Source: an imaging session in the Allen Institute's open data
# Visual cortex in a mouse that answers with its feet

By the rules of its task, this mouse missed more than half of the picture changes it was asked to report. Its legs gave a different account. It ran for about three quarters of the task, and on nine in ten of the changes it met while running it stopped dead, its speed halved within a quarter of a second. The lick that counted as the answer often came too late or never.

Excitatory neurons in its visual cortex agreed with the legs. They signalled a new picture as strongly on most misses as on hits. Because the mouse also stopped by mistake, seeing a change can be separated from acting on one, and three small and almost separate groups of cells emerge. One ramps up before each flash, one responds when the picture is new, and one fires after the animal brakes.

## The circuit and the task

Primary visual cortex (V1) supplies a ring of higher visual areas. These include the lateromedial area (LM), the anterolateral area (AL) and the anteromedial area (AM), which borders parietal cortex. Their excitatory cells carry signals between areas and combine vision with information about movement and arousal.

This Allen Institute session followed 374 excitatory cells expressing the calcium indicator GCaMP6f in one five-month-old male mouse. There were 139 in V1, 110 in LM and 97 in AL, at depths of 175 and 275 µm, and 28 in AM at 275 µm. All were imaged together about 11 times a second. Response sizes below are percentage increases in fluorescence, after removing the glow shared with the surrounding mesh of axons and dendrites, the neuropil.

The head-fixed mouse was free to run on a wheel. For an hour, a natural picture flashed for 0.25 s every 0.75 s and occasionally changed to another of a set of eight. A lick within 0.75 s of a change earned water and counted as a hit. A premature lick postponed the next change, whereas stopping carried no penalty. Of 4,797 scheduled flashes, 174 were omitted. The pictures were familiar from 17 earlier sessions, but the mouse had met omissions in only two. Five minutes of grey screen preceded and followed the task, and a short movie, shown ten times, ended the session.

## Most misses were noticed

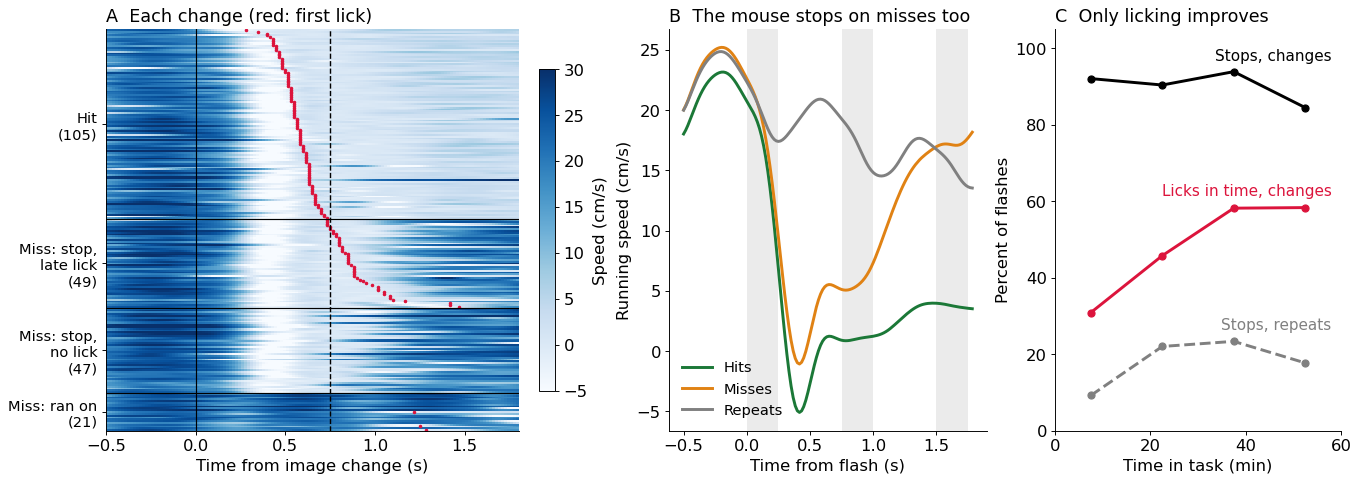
The mouse licked in time on 115 of 242 changes (48%). It was running at the moment of 222 changes and stopped on 200 of them (90%), including 96 of 117 misses. It eased off a little around every flash, starting about 0.2 s beforehand, but stopping was all or none: the wheel either carried on, usually at over 20 cm/s, or halted and rolled briefly backwards. Speed on change trials departed from speed on repeats about 0.15 s after the picture appeared. It was halved by 0.22 s, on hits and misses alike. On hits the tongue arrived about 0.35 s after that. Of the 96 misses with a stop, 49 brought a lick within 1.5 s that went unrewarded, and 47 brought none.

The mouse also made false stops, on 17% of repeats at times when a change could have come. Even so, its legs separated changes from repeats far better than its tongue did: the sensitivity index d′ was 2.2 for stopping and 1.2 for licking.

From the first quarter of the task to the last, the hit rate rose from 31% to 58%, which looks like improving perception. Yet stopping on changes went from 92% to 84%. What changed seems to have been eagerness. The median lick moved from 0.72 s to 0.55 s, false licks rose from 5% to 12% of repeats, false stops doubled, and the pupil widened by 12%.

Mice are known to slow down after a change in this task (eLife 2020, PMC7043888). In this animal the stop appears to be the first half of the answer, since 148 of 149 false licks came with one. A stop-then-lick routine that often overran the deadline would explain many of its misses.

## Change cells respond whether or not the mouse licks

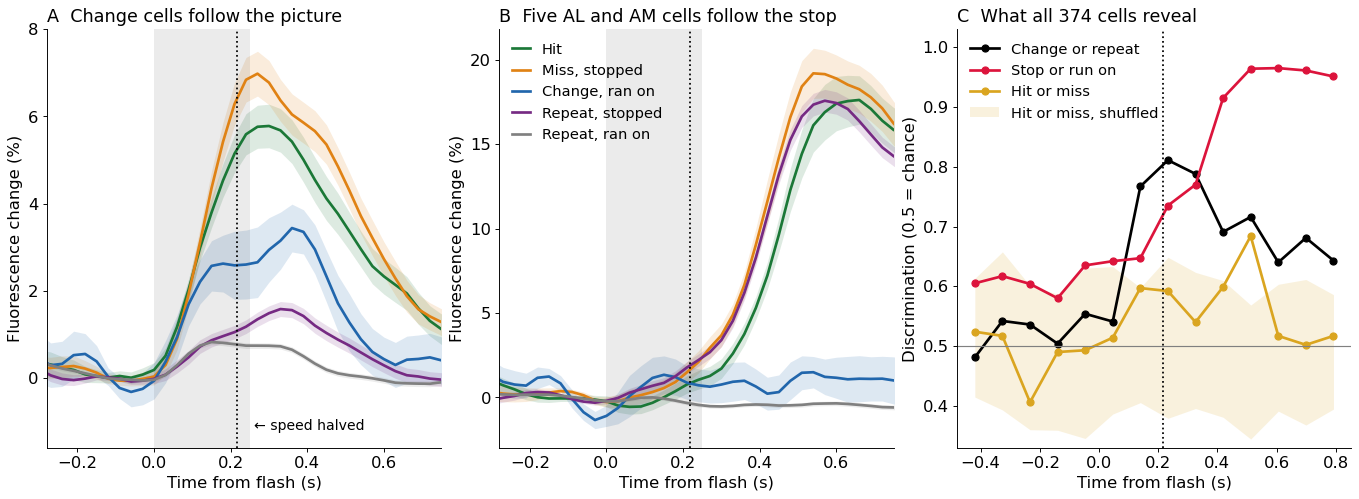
With the picture and the stop held equal, 31 cells (8%) responded more to a change than to a repeat. Seven responded less. These change cells made up 9 of 139 cells in V1, 8 of 110 in LM, 8 of 97 in AL and 6 of 28 in AM. They were not general alarms: 20 of the 31 gave more than half of their best response to only one or two pictures. Their extra activity reached half its peak at about 0.12 s, only just ahead of the wheel.

On trials not used to identify them, change cells rose by an average of 4.9% on hits and 5.6% on misses with a stop, a difference within chance (p = 0.18). They rose by 5.1% when the mouse stopped and never licked, and by only 0.8% on ordinary repeats (panel A).

The whole population behaved similarly (panel C shows single moments). On a scale where 0.5 is chance and 1 is perfect, its activity between 0.08 and 0.4 s separated changes from false stops at 0.89. In the first 0.4 s it separated hits from misses with a stop marginally at best, scoring up to 0.64 from fluorescence and 0.5 from inferred firing. Only later, as licking and drinking began, did that score reach 0.7–0.8.

The 22 changes that the mouse ran straight through are the better candidates for real failures to see. Change cells gave only 2.9% on these. Twenty of the 22 involved four of the eight pictures, but a deficit remained when the picture was held equal (p = 0.007). The V1 neuropil responded normally on these trials, whereas the AM neuropil gave about 40% of its usual response. A signal that enters V1 and fades on its way forward would fit. However, the trials are few, and part of the AM deficit reflects the absent stop.

## AL and AM cells report the stop after it has begun

About 20 cells produced more calcium transients after false stops than after the same pictures without a stop. Roughly half lay in AL or AM, which held a third of the sample. The five clearest, two in AL and three in AM, gave a large transient on 13–27% of false stops and on fewer than 3% of flashes that the mouse ran through.

As a group, these five followed the action (panel B above). They rose by 13.5% when the mouse stopped for a real change, 13.4% when it stopped for a repeat, and 1.0% when it ran through a change. Licking made almost no difference: false stops gave 13.5% with a lick and 12.9% without. Four of the five, including all three AM cells, also responded to 46 spontaneous stops in front of a blank grey screen. The other, in AL, did not, and its response during the task depended on the picture.

These cells come too late to command the stop. They reached half their peak 0.14–0.26 s after speed had already halved, whereas the same indicator revealed change cells about 0.12 s after a flash. They may receive a copy of the motor command or feedback from the body, which would suit AM's position next to parietal cortex. Late activity in the 28 AM cells identified a stop with a score of 0.96. Equal-sized samples scored 0.83 in V1, 0.74 in AL and 0.64 in LM. AM owed its lead to its three clear stop cells, and scored 0.72 without them.

Braking also jolts the brain. About a hundred cells brightened or dimmed with stops, most of them slightly. Several in upper V1 shifted by a near-constant amount without large transients, as tissue moving through the focal plane would. The V1 score is therefore suspect. The five clear cells gave intermittent large transients and kept most of their response when sideways brain movement was accounted for.

## One showing removes most of a change cell's response

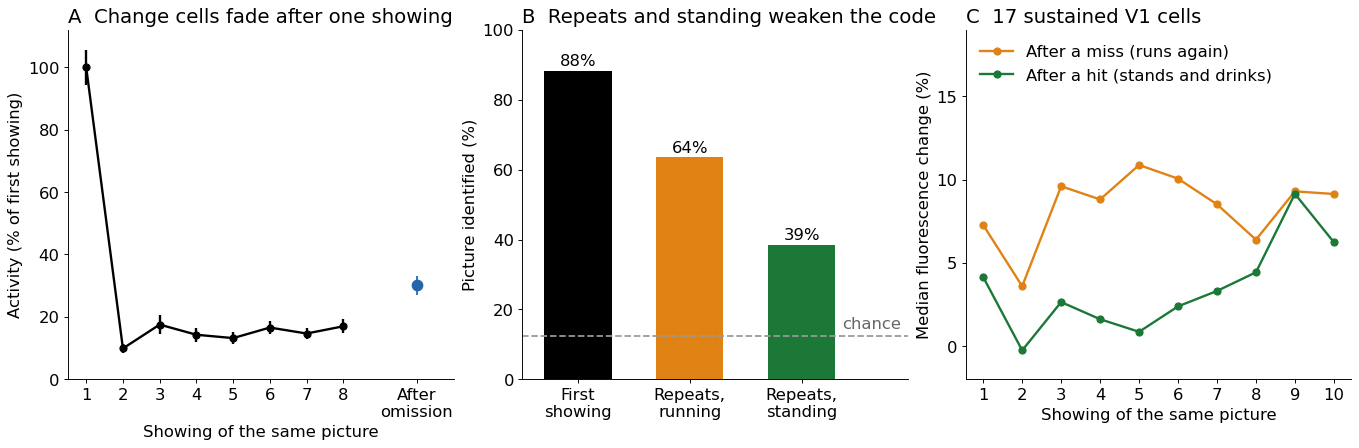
On the second showing of a picture, the inferred firing of change cells fell to 10% of its first value. It stayed near 15% through the eighth (panel A). Standing still does not explain the drop, because on the 39 second showings with the mouse running, activity was still only 21%. The whole population lost less. It identified which of the eight pictures was on the screen on 88% of first showings and on 64% of repeats while the mouse ran. Only when the mouse also stood still did this fall to 39% (panel B).

The suppression began to lift quickly. An omission lengthened the grey gap from 0.5 s to 1.25 s, and the returning picture then drove change cells to about 30% of a true change response, twice as much as comparable repeats. The mouse acted as though that picture were new. It stopped on only 5 of 55 omissions that fell when it could have expected a change, but on 40 of 55 such returning pictures (73%).

This pattern fits a published proposal that depressed synapses hold the memory of the last picture, so that anything arriving through rested synapses stands out (PLoS Computational Biology 2021, PMC8480767). That study also found that mice tend to respond to the picture after an omission.

A fixed threshold on these particular cells cannot be the whole decision, however. Their inferred firing was no higher after omissions, when the mouse usually stopped, than on the real changes it ran through. After omissions they also responded equally whether it stopped or not.

## Sustained V1 cells weaken while the mouse stands still

Not every cell gave up on repeats. Seventeen V1 cells still responded by more than 5% to the sixth and later showings of their preferred picture. The most striking, in the upper plane, answered 94% of repeats of one picture during steady running, with a median peak of about 450%. It all but ignored six of the other seven.

These sustained cells depended on how the last trial had ended (panel C above). After a miss the mouse ran again, and their median response to the third to fifth showings was 9.7%. After a hit it stood and drank, and the same pictures evoked 1.6%. Fifteen of the 17 responded less. Their responses returned to about 10% once the mouse resumed running, so slow drift is not the cause. Fourteen sustained cells in the higher areas were less affected and kept about half of their response. The V1 cells looked weaker already on the first flash of hit trials, but that difference was within chance once picture and time in the session were allowed for.

The water itself was not needed. On 220 flashes when the mouse stood still more than 8 s after any reward, the V1 cells gave only 2–3%. Running is known to amplify V1 responses (eLife 2016, PMC5030095), and the loss of that gain is the likely mechanism, although licking, a slightly smaller pupil and a small shift of the eye may contribute. In these cells, much of what would look like adaptation after a successful trial is a change in the animal's state.

## Ramp cells fill the gaps and weakly foretell false stops

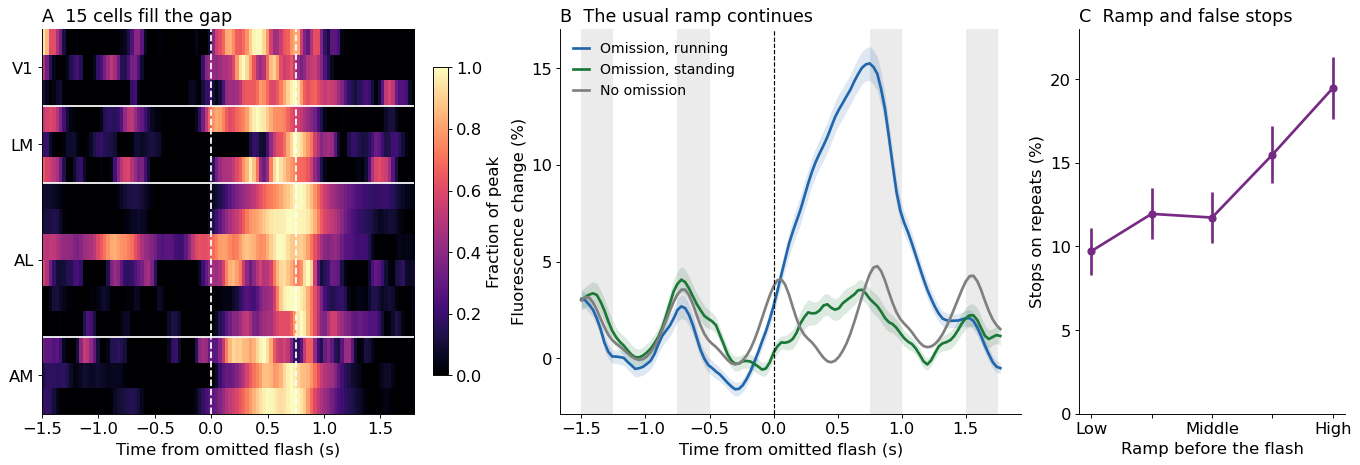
Fifteen cells (4%) became more active when a flash was omitted: three each in V1, LM and AM, and six in AL. Together they climbed to about 15% and fell when the next picture arrived. Three cells dominated, two in AL and one in AM. The strongest doubled its fluorescence.

The omission did not start this activity. Twelve of the 15 already ramped up during ordinary grey gaps, compared with 18% of other cells, and each flash cut the ramp short. An omission let it continue (panel B). Nor did the cells simply prefer grey, since minutes of blank screen drove only about a quarter as much inferred firing, even during running. The ramp also depended on state. It averaged 12.5% during omissions while the mouse ran and 2.9% while it stood.

Electrical recordings in this task likewise show ramps that continue unbroken through omissions (Science Advances 2025, PMC12094227). With familiar pictures, ramping is common in VIP inhibitory neurons and rare in excitatory cells (eLife 2020, PMC7043888). These 15 cells may be released from inhibition by VIP neurons, or may be rebounding from the previous flash. They may also follow the legs. The slowing that preceded each flash continued through an omission, from 26 to 17 cm/s, and the strongest ramp cell rose more when the mouse slowed more (rank correlation 0.44). None of these mechanisms needs a prediction of a particular picture.

The ramp bears on what the mouse does next. False stops were not accompanied by anything like a full change signal: change cells rose by 1.2%, only slightly above the ordinary 0.8% and far below the 5% of a real change. They depended instead on waiting, rising from 6% of repeats within three flashes of the previous stop to 20% after six to ten. They also depended on activity before the picture appeared. False stops followed 10% of the weakest fifth of ramps and 19% of the strongest (panel C). The relation survived allowance for waiting time, speed, early slowing, pupil, picture and time in the session, although it was weak (correlation 0.09).

Behaviour alone forecast a false stop with a score of 0.73. Adding the ramp cells raised this to 0.74, and adding all cells raised it to 0.75–0.78. The size of an omission response did not reliably forecast the next stop. A reasonable guess is that readiness to act builds elsewhere in the brain and is faintly reflected in visual cortex.

## Activity is sparse, and the busy cells change with the stimulus

During the task the median cell gave a large calcium transient, one exceeding five times its noise, about once every two and a half minutes. The median transient was a 62% rise. About 1.0% of cells gave one on a repeat and 1.6% on a change, or roughly four and six of the 374. The busiest tenth of cells produced 46% of all transients. Smaller signals were more widespread, and over the hour 204 cells (55%) showed some preference among the pictures.

The quiet cells were capable of more. The movie drove 267 cells (71%) repeatably, though most of them weakly, and only about half as many judged by inferred firing. During running it produced 1.6 transients per cell per minute, against 0.8 in the task and 0.3–0.5 on grey. A cell's rate in the task said nothing about its rate in the movie (rank correlation −0.02), although rates were consistent between the two halves of the task (0.87) and of the movie (0.60). The mouse ran for only a quarter of the movie, but the rates were just as unrelated during running alone. The task's busiest tenth and all the remaining cells had about the same average movie rate. Sparseness here probably reflects narrow tuning meeting only eight well-worn pictures, more than a fixed division into active and silent neurons, although cells silent in both would have gone uncounted.

One deep V1 cell broke the pattern. Its fluorescence rose by about 170% and stayed there, with brief dips, for nearly three and a half minutes, then returned to baseline. It had a shorter bout about half an hour later. No other cell stayed high for much longer than 20 s. Prolonged firing and a temporary failure of calcium handling are both possible.

## What this mouse shows

In this session, a sparse signal marked new pictures in all four areas, largely vanished after one showing, and was followed by a stop far more dependably than by a timely lick. A few cells, the clearest in AL and AM, then registered the stop itself. Scored by licks alone, this cortex would have seemed to detect changes that the animal failed to perceive. The wheel indicates that the animal had detected most of them.

These are correlations in one animal, with one small field of cells standing for each area and depth. Calcium imaging misses many single spikes, and cells that never lit up were probably never counted. Whether the change cells cause the stop is untested, and their lead over the legs is short enough to leave room for a faster route through subcortical structures.

